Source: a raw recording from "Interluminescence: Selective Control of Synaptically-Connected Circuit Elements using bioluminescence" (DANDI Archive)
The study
The authors ask whether light made by a luciferase released from presynaptic neurons can activate an opsin in their postsynaptic partners. In PV-Cre mice, somatosensory thalamus, which projects to barrel cortex, expresses vesicle-targeted slow-burn Gaussia luciferase (hPOMC1-26-sbGLuc); cortical PV interneurons carry an excitatory opsin in one group and none in the other (three mice each).

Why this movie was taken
It is one of a set pairing bioluminescence imaging with electrode recordings (not shown) before, during and after the luciferase substrate coelenterazine. This mouse is an opsin-negative control (male, 62 days, isoflurane). One grey wide-field panel shows barrel cortex through a saline-covered craniotomy, with a recording electrode inserted. There is no excitation light: brightness is light emitted as coelenterazine is oxidised, not a calcium or voltage signal, and single cells are not resolved. The clip runs 0-1192 s in 150 frames, about 8 s apart, each averaging 8 raw frames, so faster changes are lost. Infusion into the well is logged at 76-196 s (about frames 10-25). Pixels are binned 2x2, bright specks replaced and the image smoothed; contrast is fixed but set per movie. No motion correction. Scale not recorded; the view may be rotated or mirrored. The recording was not chosen for what it shows and may be uneventful.

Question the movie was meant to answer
Does light emission from the cortex change around the coelenterazine infusion, and if so when, where and for how long?

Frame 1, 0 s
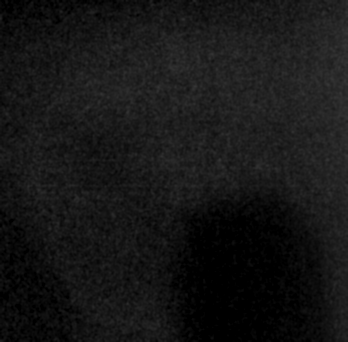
In this barrel cortex, thalamocortical axons bring whisker signals from somatosensory thalamus, ending most densely in layer 4, where they excite both principal cells and PV interneurons; PV cells answer quickly with feedforward inhibition. The thalamic neurons here express sbGLuc, and the hPOMC1-26 signal routes it into vesicles, so firing should release it near postsynaptic partners. Gaussia luciferase needs only coelenterazine and oxygen, not ATP, so it can work outside the cell. Substrate added to the well must diffuse through the saline and down into cortex before axons deep in the tissue can contribute light. Because this mouse's PV cells lack the opsin, emitted light should have no opsin to act on, leaving a control for effects of substrate and light alone.

At 0 s, 76 s before infusion, the luciferase has no added substrate and should be silent. The cortex accordingly gives only a faint, grainy, diffuse signal, probably stray light and camera background rather than luciferase emission, and it serves as the baseline. It already carries some anatomy: a slanting margin, probably of the craniotomy or well, beyond which it is dimmer, and a thin line about a tenth darker than its surroundings, probably a pial vessel absorbing stray light. A large, blurred dark area interrupts it, probably the out-of-focus electrode or its holder blocking light, though a fixed obstruction at the well edge is possible. Nothing here reports neuronal activity.

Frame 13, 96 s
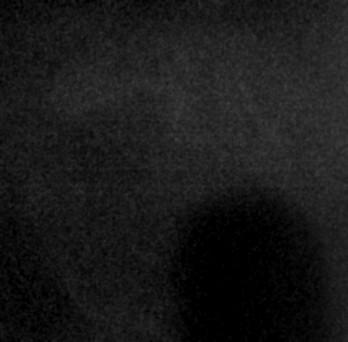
The cortex probably begins to emit light at the end of this interval. Its glow stays flat through 80 s, including the first seconds after the logged infusion start, then by 96 s brightens modestly in a broad patch beside the dark obstruction and in a fainter band next to it. Known diffusion rates would carry a small molecule like coelenterazine only about 100 µm into tissue in 20 s, so the first luciferase reached is probably superficial: sbGLuc in thalamic axons that climb to layer 1, or enzyme already secreted and lingering near the surface. Layer 4 terminals should follow later, if at all.

The obstruction stays dark, which fits a source beneath it but does not prove one. Fluid entering the well could also shift stray light, and coelenterazine glows weakly as it oxidises without enzyme. With the rise in only one sampled frame, onset remains provisional, and brightness alone cannot separate substrate arrival from neuronal release.

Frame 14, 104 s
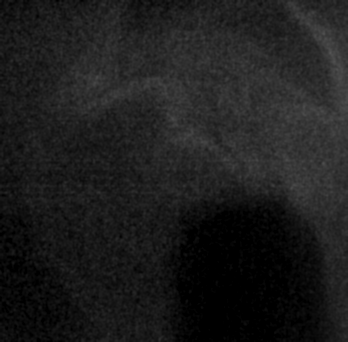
Coelenterazine is now probably being carried through the saline by infusion flow, and some of the light seems to come from fluid above the cortex rather than from axons within it. Between 96 and 104 s the diffuse glow gains structure: a curved streak appears near the edge of the view and the faint band sharpens into a winding ridge, while the added light in the broad patch beside the obstruction about doubles. Diffusion would smooth such edges, and barrels or axon arbors would not change shape within 8 s, so stirred streams of substrate fit better.

These streams could be lit by sbGLuc that leaked or was secreted into the saline, or by coelenterazine oxidising without enzyme; a moving fluid surface bending light from the tissue is another possibility. This weakens my earlier suggestion that superficial axons supplied the first light. The second rising frame supports a real onset after infusion, but the pattern cannot yet map thalamic terminals or report their release.

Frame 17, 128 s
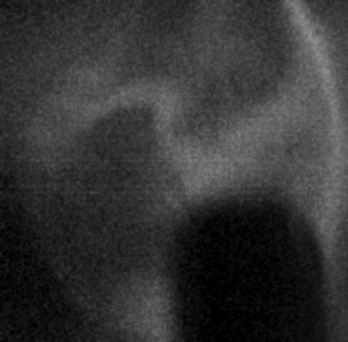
Coelenterazine is probably still being swept across the well, and more luciferase is meeting fresh substrate as infusion continues. Emission climbs steadily from 104 to 128 s, ruling out a one-frame flicker, but unevenly: the curved streak lengthens along the edge of the view, a broad band spreads inward from it to the obstruction by 120-128 s, and a separate patch appears on the obstruction's other side at 120 s and grows. A dark pocket persists between streak and band. Such reshaping within 8-16 s favours flow over diffusion into layer 4 or a change in thalamic firing.

One correction: I read the winding ridge as a stirred stream, but its bend has stayed nearly in place while brightening, so part of it may follow a fixed feature, perhaps the craniotomy margin or exposed tissue where sbGLuc has collected. Superficial axons could therefore contribute, but enzyme in the saline and enzyme-free oxidation remain possible, and release cannot be read from this.

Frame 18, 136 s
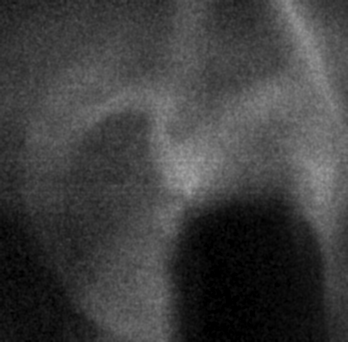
Coelenterazine is probably reaching more luciferase on both sides of the obstruction, with one site now emitting most strongly. Between 128 and 136 s a compact patch brightens where the winding ridge meets the obstruction, and the glow on the obstruction's near flank widens and joins it along the edge. On the far flank the edge streak spreads into a broad patch, and a faint new streak appears between the ridge and the edge streak, reaching in from the same margin of the view. Such rearrangement within 8 s still points to flow.

The ridge and the dark pocket it encloses keep nearly the same outline, strengthening the idea that a fixed surface feature shapes part of the pattern. The bright patch could be exposed cortex rich in sbGLuc, perhaps from axons damaged by the electrode, or fluid collecting against the obstruction; one frame cannot decide. About 60 s after infusion began, diffusion alone should have carried substrate less than about 200 µm, so layer 4 terminals probably contribute little yet.

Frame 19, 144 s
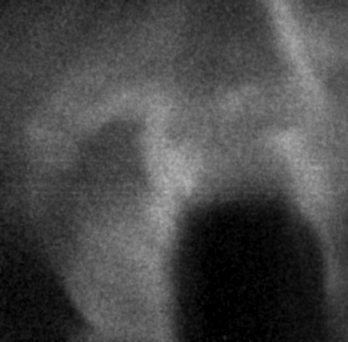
Coelenterazine-bearing saline is probably still mixing through the well, so light spreads into darker areas faster than it grows at the brightest site. Between 136 and 144 s the patch where the ridge meets the obstruction stops being compact and extends along the near flank; its peak gains only about an eighth, while the interior of the near flank brightens by about three quarters and the lower part of the dark pocket fills. Elsewhere emission rearranges: the edge streak shifts inward and broadens, the band running from it to the bright patch breaks up, and the faint streak that appeared at 136 s fades. Losing light in one place while gaining it in another within 8 s fits moving fluid, not synaptic release or steady diffusion into layer 4.

The pocket was less fixed than I said at 136 s: its lower part fills and its upper rim shifts slightly, so part of the ridge is probably fluid too. The bright site does persist, so sbGLuc-rich surface tissue there remains possible. Infusion is still running, so tissue emission is best judged once flow stops.

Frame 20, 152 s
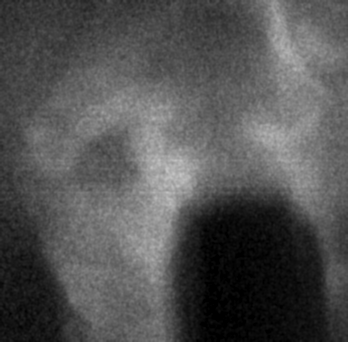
Luciferase across more of the well is probably now meeting coelenterazine, as mixing carries substrate and any free enzyme into areas that were still dim. Between 144 and 152 s the glow on the near flank strengthens right up to a sharp, dark slanting border. The same line already limited the stray light before infusion, so it is probably a fixed craniotomy or well margin, and only the first faint light now crosses it. The dark pocket shrinks to a smaller remnant and brightens slightly inside. Across the obstruction, the edge streak bends and its lower patch moves inward, again too fast for diffusion or for axons to rearrange.

The bright site stays beside the obstruction for a third frame, although its peak wanders by up to about half its own width, so part of it is probably still fluid. Its persistence only modestly favours a local sbGLuc source, such as exposed or electrode-damaged tissue. Full-length Gaussia luciferase given substrate in a tube fades with a half-life of about 7 s (PMC4897649), whereas the slow-burn variant is meant to sustain emission, so fresh substrate could keep such a source lit. None of this reports thalamic release.

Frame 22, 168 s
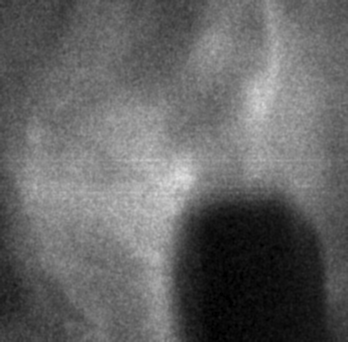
Mixing is probably spreading coelenterazine, and any luciferase freed into the saline, toward a more uniform distribution, while fresh streams still form as infusion continues. The dark pocket shrinks by 160 s and has almost vanished by 168 s. Light also crosses the slanting border into the formerly dark flank, which brightens several-fold, yet a step in brightness stays on the line of the border. This fits glowing saline spreading over a fixed craniotomy or well margin.

Across the obstruction, the edge streak straightens and its bright knot relocates, while a separate patch, faint at 160 s, becomes distinct at 168 s. Thalamic axons cannot rearrange this way, so much of the pattern still probably lies above cortex. The bright site beside the obstruction, by contrast, stays nearly in place and its peak brightens by about a fifth. That strengthens the case for a source anchored there, either sbGLuc in exposed or damaged tissue or fluid held against the electrode; its persistence after infusion would help little in separating them unless the saline around it dims first.

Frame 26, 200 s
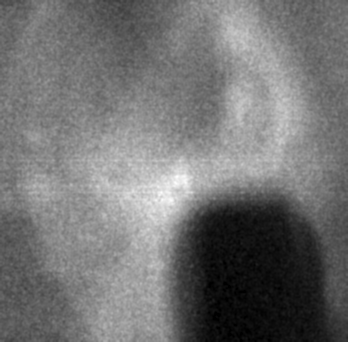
Coelenterazine-rich saline is probably still circulating as the logged infusion ends at 196 s, with luciferase emitting wherever the two mix. Across the obstruction, the edge streak broadens by 184 s, then opens into two limbs around a dimmer core by 192-200 s, while the separate patch stretches into a band and fades. This folding looks like a swirl in the fluid, not thalamic axons changing their release.

The bright site keeps its place, brightens further until about 184 s and then levels off, and by 192 s extends along the near flank; this is still consistent with sbGLuc anchored in exposed tissue or fluid held at the electrode. The flank beyond the slanting border nearly doubles in brightness while the border itself stays put, as if substrate were still being carried over a fixed margin. Other previously dim areas also rise slowly, which could be mixing or an early tissue contribution: two minutes of diffusion might reach roughly 200-300 µm, probably still above most layer 4 terminals. Whether the swirls now subside will help separate fluid from cortex.

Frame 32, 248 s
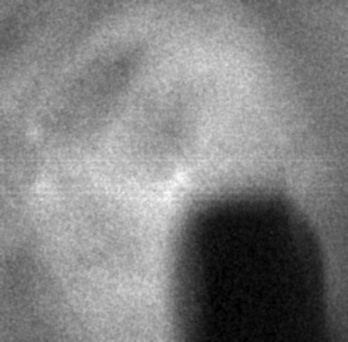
Coelenterazine-rich saline is probably still circulating about 50 s after the logged infusion ended, but mixing is smoothing it, so luciferase now emits more evenly. The two limbs of the edge streak merge into a broad glow by 208-216 s. The dim wedge beside it drifts, narrows and nearly fills by 248 s. A second dim lane becomes distinct at 232 s, with a faint arc curling around it, so residual flow still shapes the pattern.

The bright site beside the obstruction hardly moves or changes in brightness while fluid passes it. A small spot across the near flank also holds its place and brightens by about a quarter, with a fainter one nearby. Several stationary sites favour sbGLuc fixed at the cortical surface, though fluid or enzyme trapped there could look alike.

The slanting border stays on its line and only loses contrast as light spreads over it. No decay has begun: total emission is still rising, and a deeper thalamic-terminal contribution remains hidden beneath the surface glow.

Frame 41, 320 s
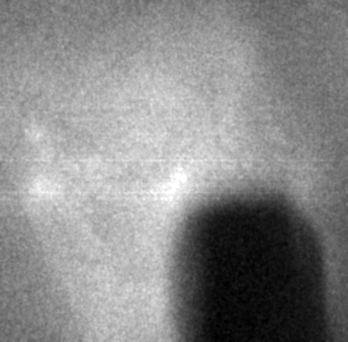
Luciferase held at fixed sites now stands out from the saline, probably because the stirring left by the infusion is dying away. The dim wedge fades into its surroundings by 288 s. The second dim lane drifts between the bright site and the spot across the near flank, then largely fills by 320 s. Far from the obstruction, the broad swirl gives way to a smoother glow without losing light, as expected if substrate is evening out; total emission still creeps up and levels off by about 310-320 s, so no decline has started.

The bright site becomes brighter by 288-304 s, reaching the top of the display range, so its true peak and size cannot be followed from here; the near-flank spot brightens by 256 s and stays put. Fixed sources that persist as the fluid pattern dissolves favour sbGLuc in surface or injured tissue, though enzyme trapped there still fits.

Four minutes after infusion began, diffusing coelenterazine could be nearing upper layer 4, so terminals might add to the diffuse glow. Scattering would blur them, and nothing here isolates thalamic release.

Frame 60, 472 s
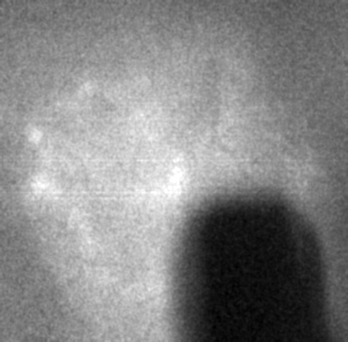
Emission passes its maximum in this interval, probably because luciferase in the saline is beginning to run short of coelenterazine, or to lose activity, faster than new sites light up. Total light is greatest at about 310-350 s and then falls slowly. Far from the obstruction the glow weakens from about 350 s, most clearly by 424-472 s, whereas within the rounded central area it brightens by about a tenth until roughly 400 s before it too turns down. Substrate reaching enzyme in superficial cortex could explain that lag; a slowly clearing pool of bright saline over the centre is an alternative.

The fixed sites persist. The bright site stays strong, a smaller near-flank spot sharpens from 368 s, and a short oblique streak below it, first visible around 368 s, recurs in place through 472 s. A further spot beyond them is clear at 472 s. Together they partly outline the rounded area, perhaps the craniotomy, with sbGLuc at its cut or exposed edges; enzyme trapped along the rim is an alternative.

About 400 s after infusion began, diffusion could reach roughly 400 µm, near layer 4. Thalamic terminals may therefore contribute to the blurred interior glow, but no barrel pattern or release-related change can be identified.

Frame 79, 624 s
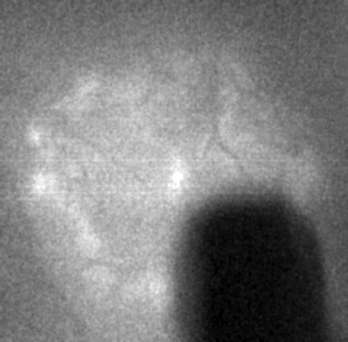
The cortical surface shows through the glow more clearly now, probably because less light from the saline lies over it: what look like blood vessels stand out as shadows. A thin, dark, curved line beyond the bright site, hinted at by 472 s, forks toward the obstruction by about 576 s and holds its place through 624 s. It matches a faint dark line already present in the stray light before infusion, so the vessel did not form or fill; its shadow was washed out while the saline glowed and is coming back. Haemoglobin absorbs Gaussia's blue light strongly. Because stray light also showed the vessel, a dark line alone does not prove emission from beneath, but its return as the haze falls fits a growing share from at or below the surface. A dural fold could look similar.

The diffuse glow, both inside and outside the rounded area, fades slowly, consistent with substrate running down. The oblique streak persists and lengthens, and with the fixed spots and a streak on the opposite rim it outlines the area more fully, supporting sbGLuc or trapped enzyme at a craniotomy edge. The bright site narrows but stays strong.

Diffusion could by now have reached layer 4, yet the interior does not brighten, so no growing thalamic-terminal contribution is evident.

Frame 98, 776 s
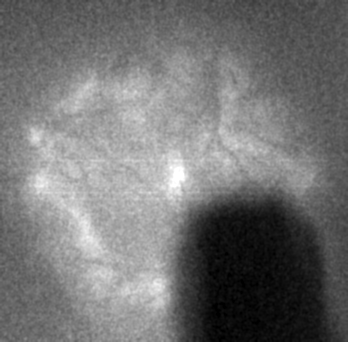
Fixed luciferase at or in the cortex now probably makes up a growing share of the emission, as the saline above it loses substrate or active enzyme. From 624 to 776 s the glow outside the rounded area falls by about an eighth and the interior by less, while the oblique streak, the patch below it and a band beside the dark trunk hold their brightness or gain a few percent. Since the haze over them is falling, their own output has probably risen, as if substrate were still reaching enzyme there. Not all sites share this: the small near-flank spots and the streak on the opposite rim dim slightly, though all stay put.

The dark line beyond the bright site also becomes clearer, a trunk that forks toward the obstruction and keeps that shape through 776 s. Branching strengthens the case for a surface vessel whose haemoglobin absorbs luciferase light. The brighter band beside it, running along the obstruction's far shoulder, may be more of the sbGLuc-rich margin.

The bright site's narrowing at 624 s did not last; it is slightly broader again by 776 s, though its peak is off the display range. Slow-burn emission fits this persistence about 11 minutes after onset, but without barrel-like patches the interior glow cannot be assigned to layer 4 terminals.

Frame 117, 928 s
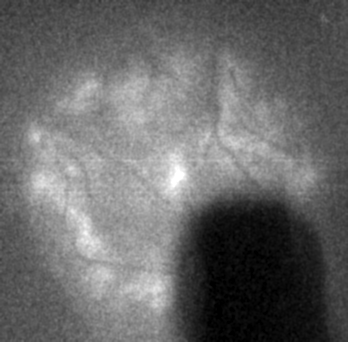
Emission from within or just on the cortex now probably outweighs light from the saline, because vessel-like shadows strengthen across much of the exposed area. From 776 to 928 s the glow outside the rounded area keeps fading, while the forked trunk sharpens and one branch can be followed almost to the obstruction. Finer dark lines, some just discernible earlier, become easy to see on the near flank: one curves past a small bright spot by 880 s, and another runs below the oblique streak. Haemoglobin in pial vessels absorbing luciferase light, with less haze above, explains this best, although clearer saline or better focus could also sharpen them.

By 928 s a thin dark line is also apparent across the upper part of the oblique streak. If it is a vessel, part of that streak lies beneath it, favouring sbGLuc in superficial tissue over my earlier idea of a source at the craniotomy edge.

The bright site and the oblique streak keep their output about 14 minutes after onset, fitting sustained slow-burn emission, while the smaller near-flank spots lose about a tenth. The mottled interior resembles light divided by vessels more than barrels, so thalamic release remains unresolved.

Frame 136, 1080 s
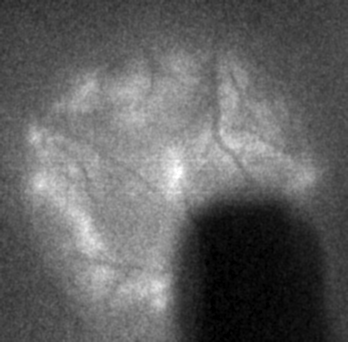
Emission from at or just beneath the cortical surface probably still dominates, as substrate or active luciferase in the overlying saline continues to run down. From 928 to 1080 s the glow outside the exposed area dims a little more, while the forked trunk darkens and its branch toward the obstruction becomes easy to follow. A long, thin line running from the near-flank rim toward the bright site also becomes clearer, in the same position from 1008 s. These repeatable shadows strengthen the pial-vessel reading. The trunk deepens without widening, so less haze explains it and there is no sign of dilation.

The bright site loses its sharp peak after about 976 s, leaving an elongated glow; local sbGLuc may be exhausting its substrate or slowly inactivating, though overlying fluid could also have shifted.

The line crossing the oblique streak holds its place throughout, too fine to follow in every single frame. It still supports placing part of that source beneath a vessel. The interior shows no barrel pattern or surge attributable to thalamic release.

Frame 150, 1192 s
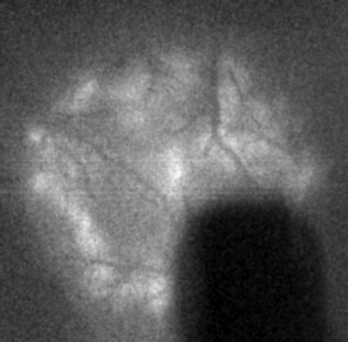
Luciferase at or just beneath the cortical surface probably still emits, slowly losing output as substrate is used up or enzyme inactivates. Between 1080 and 1192 s the elongated bright site, oblique streak and rim patches keep their places but dim by roughly 5-8%, much as the interior does, while the glow beyond the exposed area falls by a similar or larger fraction. Fixed sources and haze are now fading together, where earlier the haze alone fell. The forked trunk and its short second branch toward the bright site stay dark. A thin line also separates the lower end of the oblique streak from the neighbouring patch in frame after frame, so the two may be one sbGLuc-rich source divided by a pial vessel. Less overlying haze probably keeps these vessels visible; nothing shows that they changed calibre.

Emission therefore began about 20 s after infusion started and, more than 18 minutes later, still keeps over half of its greatest rise, making its full duration unknown. Such persistence fits slow-burn luciferase with lingering coelenterazine, but neither thalamic release nor a layer 4 source can be identified from this light alone.

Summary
Thalamocortical axons carry whisker signals into barrel cortex, and here they express vesicle-targeted sbGLuc, which emits light only when it oxidises coelenterazine. Before infusion (0-80 s) the cortex gives only a faint background, probably stray light, in which a fixed slanting margin and a faint vessel-like line can already be made out. Emission begins by 96 s, about 20 s after infusion starts. From 104 to 248 s streaks and swirls reshape within single 8 s intervals, which fits substrate carried by moving saline rather than diffusion into layer 4 or changing axonal release.

As stirring subsides (248-320 s), fixed sites stand out, including one bright site beside the obstruction, probably the electrode or its holder. Total light peaks at about 310-350 s. The surrounding glow fades from about 350 s, the centre only after about 400 s, probably as substrate or active enzyme runs down, while some rim sites hold or slightly gain light until about 850 s. The vessel-like lines, washed out while the saline glowed, return from about 472-624 s and sharpen to 1192 s, which suggests that a growing share of the light comes from at or beneath the cortical surface. Slow-burn emission with lingering substrate would explain its persistence.

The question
Partly answered. Light emission clearly changes around infusion: it is flat through 80 s, rises at 96 s, reaches half its maximum rise by 160 s, stays within a tenth of that maximum from about 250 to 530 s, and keeps just over half of it at 1192 s, so its full duration is unknown. Where it comes from is less clear. Frames from 104 to 248 s suggest much light from the saline, whereas those from 624 to 1192 s show a stable, vessel-crossed exposed area with bright sites beside the obstruction and around the rim. Tissue onset is hidden under the early fluid glow. Light alone cannot separate layer 4 terminals from superficial axons or enzyme-free oxidation, nor show presynaptic release. One control mouse, without the electrode data, says nothing about opsin activation.

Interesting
1. Light moves with the saline (104-248 s). Luciferase may have leaked or been secreted into the well, or coelenterazine may be oxidising without enzyme. I am fairly confident about flow, unsure of the source. Assay well fluid for luciferase, and infuse substrate in mice lacking sbGLuc.

2. Fixed bright sites persist beside the obstruction and around the exposed area (624-1192 s), and the other recordings I compared, two opsin-negative and one opsin-positive, also end with bright sites around the rim. Cut or electrode-injured tissue could expose sbGLuc or admit substrate more easily; trapped enzyme or thicker fluid at the rim could look alike. Their stability is clear, their cause is a guess. Rinse the well and re-image, move the electrode, and compare with sbGLuc histology.

3. A forked dark line is about 10% darker than its surroundings before infusion, about 3% at 208-248 s and about 24% by the end. Haemoglobin in a pial vessel probably absorbs the light while saline glow dilutes the shadow, making its contrast a possible measure of tissue versus saline light. Another opsin-negative recording shows the same loss and return. Stray light also shows the vessel, so a shadow alone does not prove light from below, and clearing fluid remains possible. Overlay a vascular dye or green-reflectance map, and replace the saline to see whether contrast rises.

